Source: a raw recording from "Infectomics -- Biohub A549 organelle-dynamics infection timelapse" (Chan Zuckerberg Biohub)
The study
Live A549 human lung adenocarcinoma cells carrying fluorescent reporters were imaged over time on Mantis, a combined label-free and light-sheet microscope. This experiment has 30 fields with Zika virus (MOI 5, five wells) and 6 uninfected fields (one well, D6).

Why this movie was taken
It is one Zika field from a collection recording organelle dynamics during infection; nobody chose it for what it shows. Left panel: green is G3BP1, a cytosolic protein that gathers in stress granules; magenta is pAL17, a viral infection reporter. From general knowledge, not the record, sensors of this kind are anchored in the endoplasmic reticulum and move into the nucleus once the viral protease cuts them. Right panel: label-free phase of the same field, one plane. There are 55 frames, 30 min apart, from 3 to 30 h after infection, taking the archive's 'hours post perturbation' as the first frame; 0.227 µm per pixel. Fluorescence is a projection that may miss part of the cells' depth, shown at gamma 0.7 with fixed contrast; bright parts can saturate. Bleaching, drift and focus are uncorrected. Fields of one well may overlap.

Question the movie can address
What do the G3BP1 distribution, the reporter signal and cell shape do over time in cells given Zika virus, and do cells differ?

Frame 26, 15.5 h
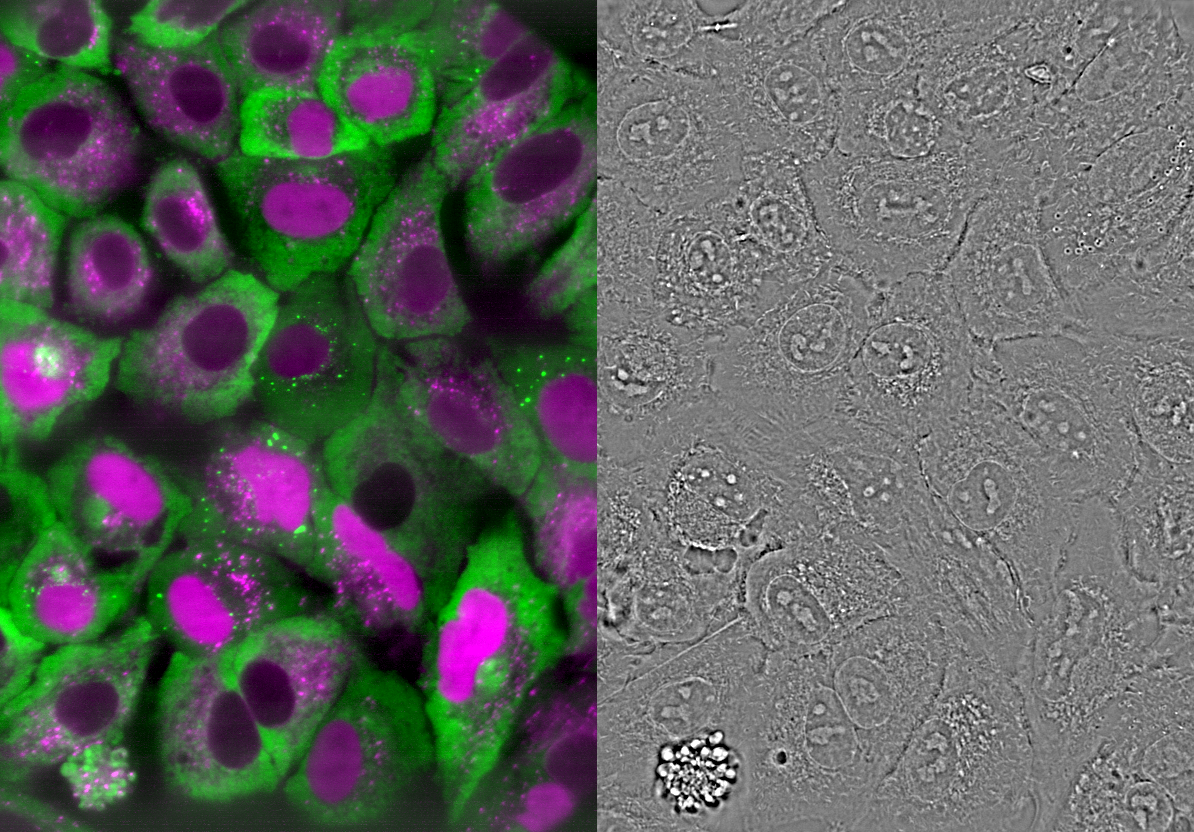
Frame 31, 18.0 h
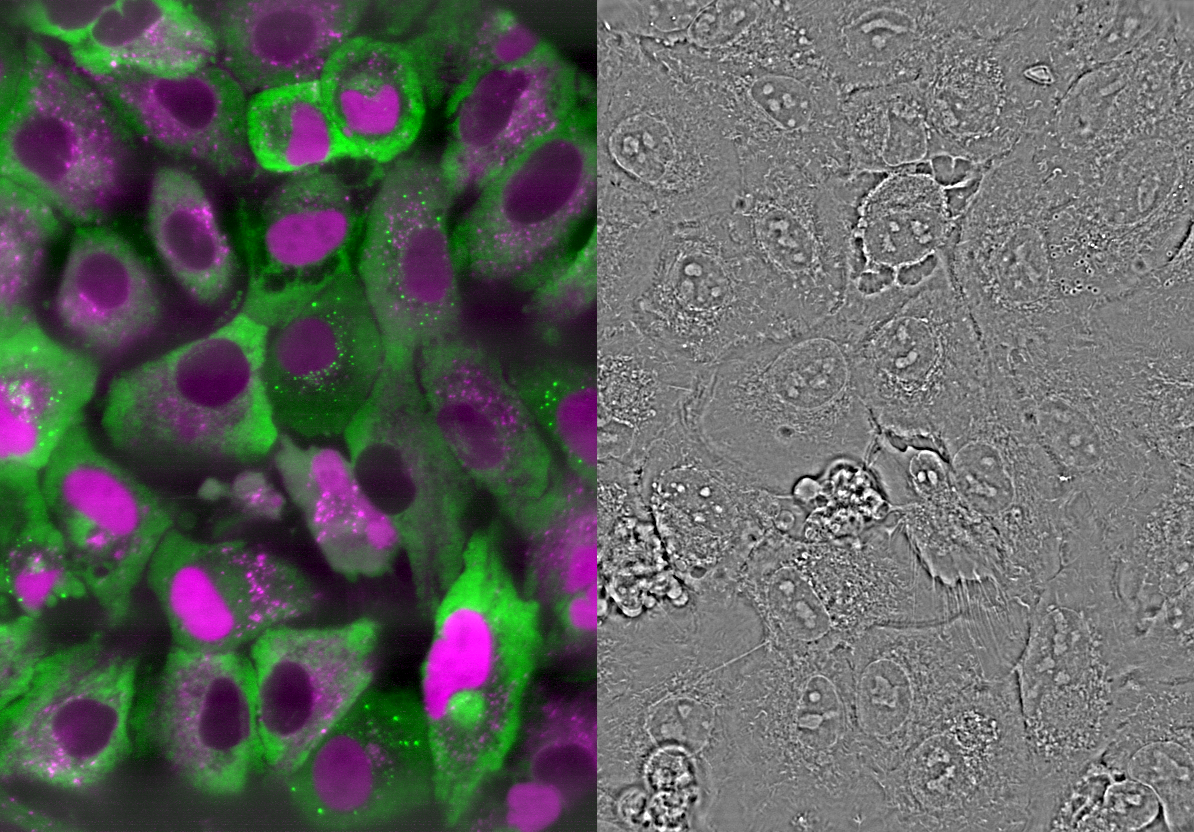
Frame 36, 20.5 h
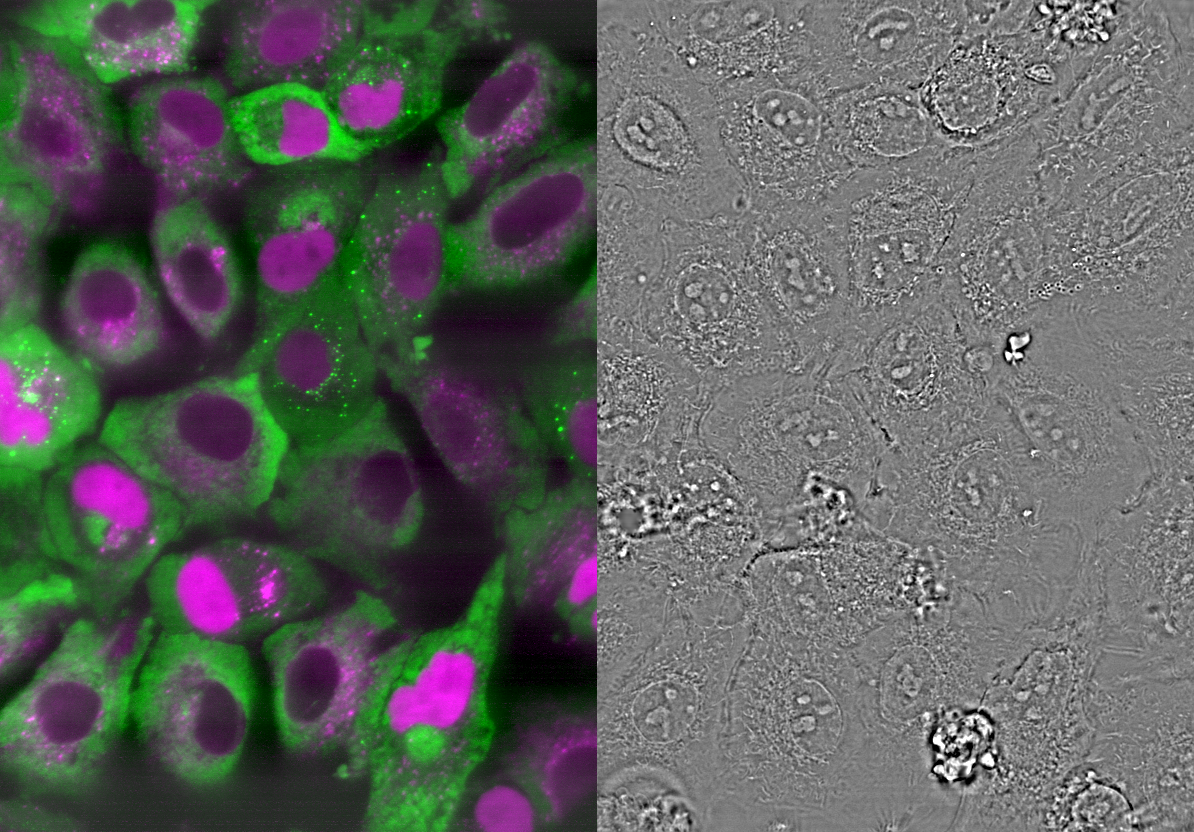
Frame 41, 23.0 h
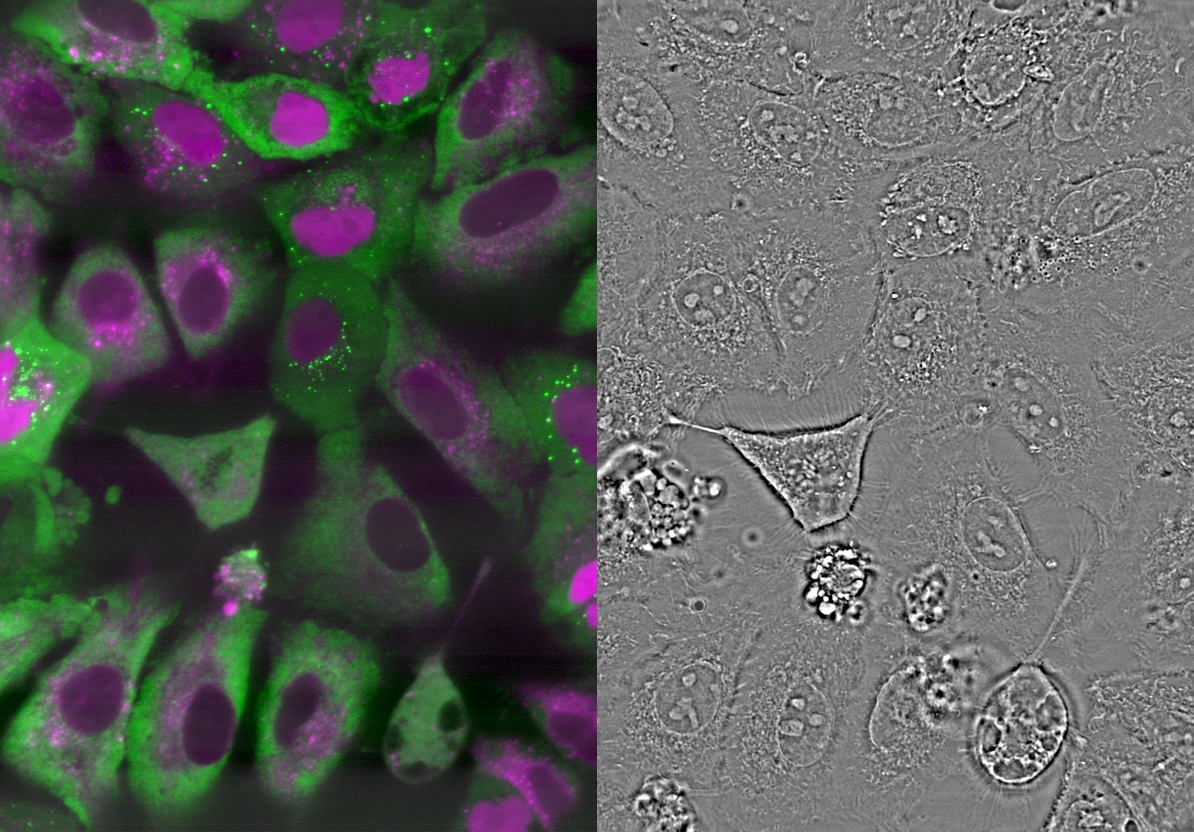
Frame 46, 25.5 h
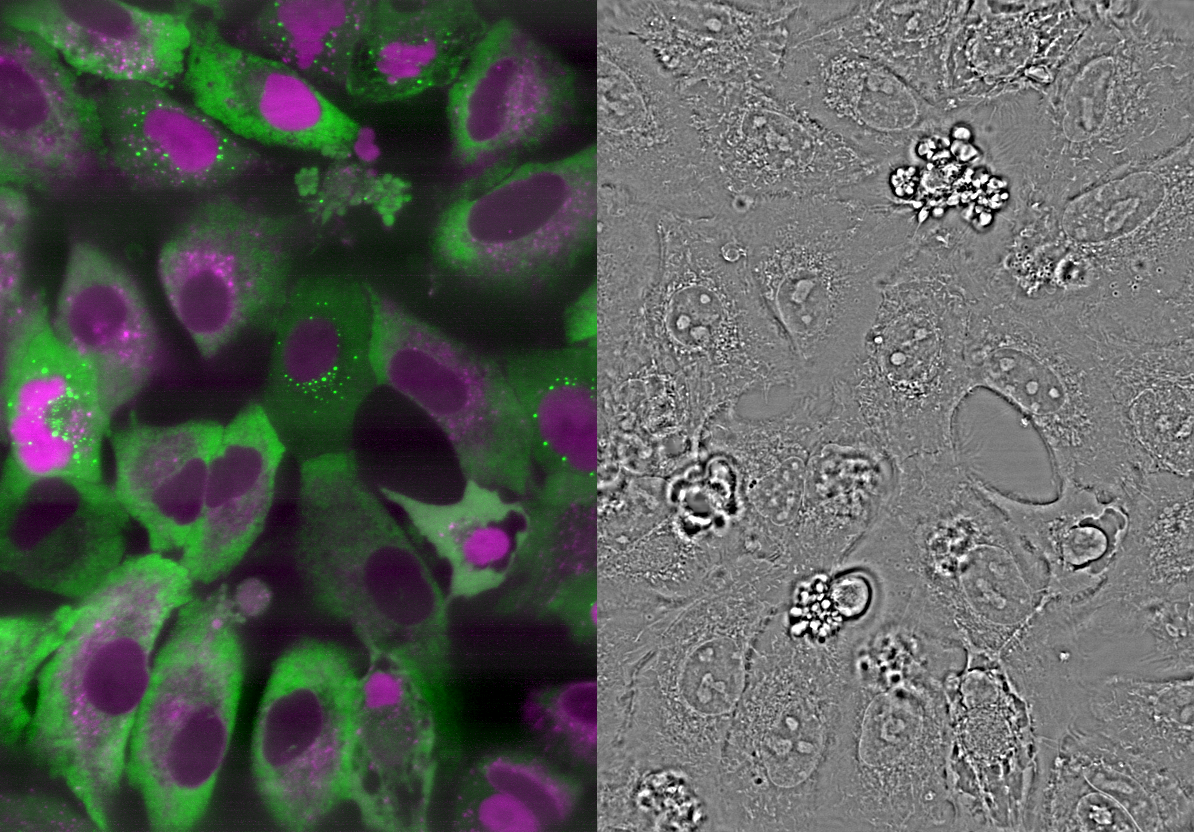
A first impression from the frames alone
A hollow-looking juxtanuclear G3BP1 structure disappears as scattered foci appear in the same cell. Seen: a G3BP1 patch beside the notched nucleus looks ring- or horseshoe-shaped around a darker centre at 20.5-22 h. It is intact at 22.5 h. By 23 h it has scattered and a few cytoplasmic foci are visible, and the cell has blebbed apart by 24.5 h. Inference: a ring suggests G3BP1 coating or surrounding something, such as a viral membrane compartment or vacuole, rather than a solid aggregate. The near-coincident change suggests that G3BP1 held there was released and re-condensed as granules. If so, viral sequestration of G3BP1 could have been restraining granules. The pools may be unrelated, and projection could create the apparent hole.

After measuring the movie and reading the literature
Stress-granule protein leaves perinuclear patch as foci appear
In one Zika-exposed lung cell a stress-granule protein that had built up beside the nucleus left that site within half an hour as small bright dots appeared elsewhere, but most cells nearby formed such dots without ever showing a patch.

The evidence that matters most here is negative. No stain, photoconversion or volume is available, so what the patch surrounds and where its G3BP1 goes are untested. And in the parts of this field I followed, 8 of 11 cells formed G3BP1 foci with no visible patch beforehand. Release from a patch is not how foci usually arise.

The observation itself holds. From about 19 h the cell builds a G3BP1 horseshoe around a reporter-rich centre. Between 22.5 and 23.0 h the patch mean falls from 0.372 to 0.176, leaving fine grains in the same outline. Strictly defined foci elsewhere in the cell rise from 0 to 8 in that interval. The cell blebs apart at 24.5 h. Neighbours stay sharp and pixels are unsaturated, so the loss is unlikely to come from focus or display. The projection could, however, turn a cup into an apparent hole, and material moving out of depth cannot be excluded.

Foci carry only 3-7% of the lost signal. Cytosol brightens on one side and not the other. Release into cytosol is therefore an inference.

In field B6 I measured four more hand-picked cells. One fades its patch and then gains foci, 0 to 11. One gains 12 foci with its patch at its peak, then loses part of the patch one frame later and lives on. A third loses its patch twice, with weak foci changes, and between them rebuilds it while several foci remain. A fourth runs backward: 13 foci fall to 1 as a patch forms. So 3 of 5 loss events coincide clearly with foci, in no fixed order. Three other cells carry patch and foci together for hours. Foci also wax and wane without a patch in the neighbour.

Sharp foci belong to infection in this sample: 1-5 per frame in the uninfected movie, tens in all five Zika fields from mid-infection. Patches are seen by eye only in Zika fields, but my automatic patch count failed to separate the control.

The best reading is a shared upstream change disturbing a labile juxtanuclear pool in some cells. Restraint of granules by sequestration is not supported as a rule, and coincidence remains a serious rival. The nearest paper, PMC6613768, shows G3BP1 at Zika replication complexes in fixed cells; PMC10830107 reports no enrichment there, in RNase L-deficient A549 cells. What is left as new is the live, sometimes reversed, time course. A blinded tally with an ER or dsRNA marker would decide it.

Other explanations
1. Sequestration restrains granules and release forms them (first reader): about 10%. For: order in B6-c and this cell. Against: foci before patch loss in B6-b, foci before the patch in B6-a, coexistence in 3 cells, 8 of 11 D5 onsets without a patch, foci holding only 3-7% of the lost signal.
2. Unrelated pools or coincidence, with foci common in this field anyway: about 25%. For: the 8 of 11 tally; foci wax and wane alone in the cell to the right of this one (present f30-31, perinuclear f33-34, nearly gone f35, back f36; by eye); cells were picked by eye. Against: 3 sharp coincidences and one reversal in the 5 measured cells.
3. Late sign of dying: about 10%. For: this cell is fragmented at f44; B6-d loses its patch at f41, just before it fragments. Against: B6-b survives to at least f44 after break-up; B6-d survives its f24 dip by 8 h; B6-a died with its patch intact.
4. Projection, defocus or the patch leaving the imaged depth: about 5% for this loss. Against: grains stay in the same outline, neighbours stay sharp. The apparent hole could still be a projected cup.
5. Foci are RNase L-dependent bodies, not stress granules: compatible with the explanation; untested.
6. Reporter bleed-through: unlikely; reporter nucleus is unchanged (0.410 -> 0.402) as green falls.

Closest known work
Nearest: PMC6613768 (opened, passages). Fixed Zika-infected Huh7 cells: G3BP1 strongly colocalises with dsRNA at replication complexes and co-sediments with them; about 10% of infected cells have SG foci by TIA-1; concludes that SG proteins are sequestered. Same: G3BP1 at the presumed replication site. Left as new: the live time course, abrupt loss, and possible exchange with foci.
PMC10830107 (opened). Fixed RNase L-knockout A549 cells: 10% of Zika-infected cells have SGs; G3BP1 NOT enriched in replication organelles; eIF4A inhibition condenses viral RNA with G3BP1. Conflicts with a G3BP1 patch at the organelle and so counts against my compartment identity.
PMC10754076 (opened, passages). Live ER-marker imaging of Zika perinuclear replication compartments; similar place; returned passages do not treat G3BP1.
PMC5531678, PMC11236161, PMC8857493: abstracts only, not opened (flavivirus inhibition or disassembly of SGs). Live SG oscillation in hepatitis C infection is recalled from memory; the search did not return it.

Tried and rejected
A check: ROI leaked into a bright neighbour and foci threshold was lax; only its saturation figures are used. A check: field-wide foci count gave 71-271 in D6, so failed its control; its per-cell centres for parts of B6-a and B6-b ignored the panel header and are replaced by a check. A check: strict filter gives 1-5 in D6 and up to 83 in Zika fields. A check: automatic patch detector failed its control and is not used. B6-d ratios at f26-30 (2.39, 4.89, 4.32) are inflated by a vacuolated, dark cytosol; only the f22, f24 and f32-41 values are comparable. My first version said B6-b lost its patch and that simple exchange was often seen; both are narrowed. Cells were chosen by eye, the tally was unblinded and of part of one field, and one of four control movies was opened.

